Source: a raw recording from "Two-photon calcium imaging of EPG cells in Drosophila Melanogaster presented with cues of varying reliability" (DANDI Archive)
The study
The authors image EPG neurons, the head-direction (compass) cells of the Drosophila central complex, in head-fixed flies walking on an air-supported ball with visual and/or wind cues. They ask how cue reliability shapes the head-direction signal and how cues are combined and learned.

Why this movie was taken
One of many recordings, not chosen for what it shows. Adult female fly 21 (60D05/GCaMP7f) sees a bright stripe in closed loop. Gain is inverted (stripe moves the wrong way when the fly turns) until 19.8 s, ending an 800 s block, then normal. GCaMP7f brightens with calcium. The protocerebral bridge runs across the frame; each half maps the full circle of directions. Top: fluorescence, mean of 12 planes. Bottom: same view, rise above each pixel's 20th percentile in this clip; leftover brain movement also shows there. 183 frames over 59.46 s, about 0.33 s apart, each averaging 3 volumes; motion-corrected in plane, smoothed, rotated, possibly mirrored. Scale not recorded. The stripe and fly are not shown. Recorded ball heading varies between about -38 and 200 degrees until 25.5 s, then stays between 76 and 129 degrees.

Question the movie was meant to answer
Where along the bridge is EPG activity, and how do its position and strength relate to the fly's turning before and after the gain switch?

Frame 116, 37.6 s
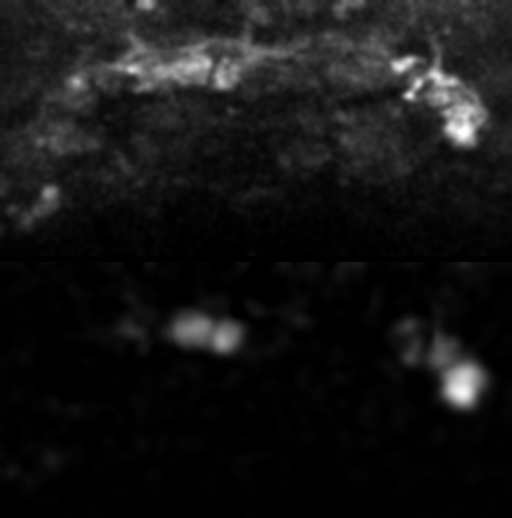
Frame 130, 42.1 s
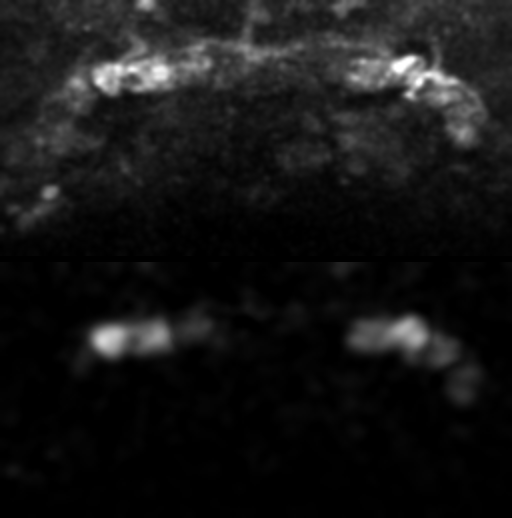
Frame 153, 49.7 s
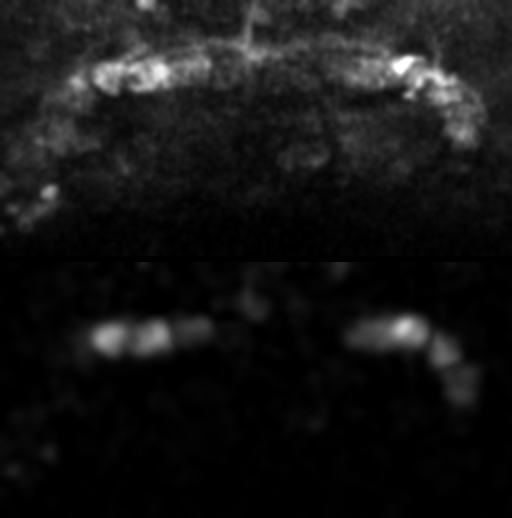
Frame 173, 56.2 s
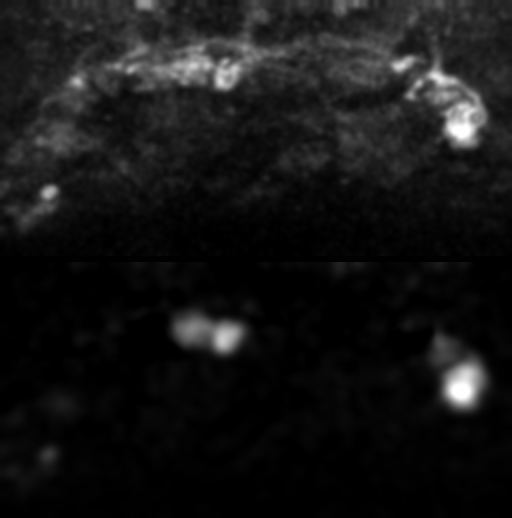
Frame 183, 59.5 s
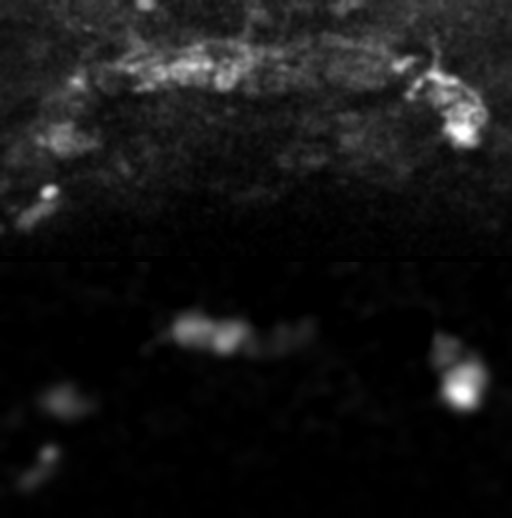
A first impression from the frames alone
The compass oscillates about every two seconds while recorded heading barely changes. Frames: the bump is sharp at 44.8, 47.4, 49.0, 53.3 and 54.9 s and broad and shifted by very roughly 70 degrees or more at 45.7, 48.0, 52.6 and 54.2 s. Recorded heading stays between 107 and 118 degrees from 45.0 to 49.5 s. A roughly 2 s cycle sampled every 1.5 s is caught at several phases: the heading samples at 45.0 and 48.0 s fall close to a sharp and a broad state yet differ by no more than 11 degrees. Inference: smooth alternating turns of matching size are therefore a poor explanation. The bump may be wavering between two preferred sites (for example stripe-anchored and self-motion estimates), or very brief turns fall between samples.

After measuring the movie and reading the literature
Compass swings fit turns missed by sparse sampling
In this one fly the compass activity does swing back and forth by about 40 to 70 degrees every couple of seconds, but once the usual short delay of the signal is allowed for, it agrees with all eight sparse heading readings, so small turns between readings are the likeliest, though unseen, cause.

The test that would settle this, bump against full-rate heading, cannot be run: the clip lists heading only every 1.5 s. What follows concerns one fly.

The compass bump really does swing. With the protocerebral bridge unrolled and its activity read as an angle, the bump moves back and forth between 42 and 56 s, mostly by 42-72 degrees at intervals of about 1.3-2.6 s. Both halves move together (r = 0.995), the fibre tract stays put to half a pixel and background is steady. Averaging 12 planes and three volumes could broaden or slightly delay a moving bump, but could not create this. The rhythm is loose (p = 0.076), and two preferred sites are not shown.

The striking part was that the fly hardly turned. That compared heading and bump at the same instant. EPG calcium trails heading by about 200 ms in another study (PMC10881393), and here by 0.30 s, measured on 24-42 s, before the stretch in question (r = 0.93). With that delay, the bump sits between -133 and -165 degrees at 8 of 8 samples from 43.5 to 54 s, while heading is 96-119. The offset varies by 11 degrees, against 23 at zero lag and about 20 at random or jittered times (p = 0.023 and 0.008). Only 3.3 % of lags between -3 and 3 s do as well, and the left half, the right half and a simple contrast measure agree. The pair at 45.0 and 48.0 s, a sharp and a broad state, falls at similar angles 0.3 s later (-133 and -148).

Some measurements go against a clean match. In 42-57 s the bump moved 0.54 degrees per degree of heading change, against 0.75 earlier, and the level correlation in the eight samples is only 0.27. Offset drifts across the clip. In rec_15981916, 1 of 5 other movies, a similar swing comes with listed heading jumps (|r| = 0.93 at 33-48 s), but the lag is shorter and the relation fails at 0.3 s in a later window. In 3 of 6 movies a cruder tracker found little relation after the switch, so I make no group claim.

Inference: the fly held a rough course with alternating turns, which the sparse list caught at similar headings (about 78 %). Extra wobble from cue conflict or network noise is not excluded. A bump that follows heading is the premise of the source paper, so the finding is ordinary. The claim of a swing without turning is not supported, rather than disproved.

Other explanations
1. Wavering between stripe-anchored and self-motion estimates: about 10 %. For: 800 s of inverted gain came before; offset drifts from about -185 to -305 deg across the clip; slope falls to 0.54 in the queried stretch. Against: imposed conflict ended at 19.8 s; the lagged offset is tight at 8 of 8 samples; intermediate phases are occupied. No darkness recording was available for the decisive test.
2. Intrinsic jitter of the network while the fly hardly turns: about 8 %. For: noise-like spectrum; low level correlation. Against: jitter would have to land within a narrow range at all eight lagged samples.
3. Mixture, real turns plus extra jitter: not separable from the best explanation here; the two rivals above include cases where the extra part dominates.
4. Movement, focus or display artefact: about 2 %. Mean of 12 planes and three-volume averaging can blur or broaden a moving bump and delay it slightly, but cannot make both halves swing in register while the tract stays still.
5. Separate change in bump width: about 2 %. Peak height follows phase here (r = 0.61) and at 24-42 s (0.69); half-height width is 4.0 against 4.6 segments.

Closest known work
Nearest: PMC10881393 (opened, passages): EPG phase in the bridge follows heading during held-course walking, delay about 200 ms. Same relation, different task; nothing of substance is left as new here, only that it continues after a gain switch in one fly.
PMC12321575 (opened, passages): source paper; bump tracks heading, some flies remap under inverted gain; no 2 s swing in the passages read.
PMC5440168 (opened, passages): turn signals shift the compass bump; P-EN latency about 125-150 ms; no gain inversion.
PMC13450861 (opened, passages): model in which bump fluctuations reflect uncertainty; bears on the jitter rival.
PMC10060160 (search abstract only): mouse compass drift and reorientation; different animal.

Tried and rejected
The first report said slope near one over the whole normal-gain stretch: that was the level slope (about 0.9); the slope of changes is 0.72 over 24-58.5 s. Narrowed.
Pixel-PCA tracking in all movies is unreliable: it makes false full turns (430 deg in one main-movie window). With the whitened version, change r at 0.3 s after the switch has absolute value above 0.5 in 3 of 6 movies (main 0.64, rec_15981916 -0.79, rec_15981908 0.61) and below 0.4 in 3 (rec_15981907, 15, 19). Signs also flip between the periods in rec_15981916 and rec_15981907, which could be tracker error or the gain change. I draw no group claim.
Swings during quiet sampled heading (range up to 12 deg over 4 samples): PCA phase ranges were 43-56 deg in 3 of 3 such windows of rec_15981916, 35-119 in 4 of rec_15981907, and 19-97 in 4 of rec_15981915. These neither confirm nor exclude jitter, given tracker error and sparse heading.
The 2 s spectral test did not reach p < 0.05.

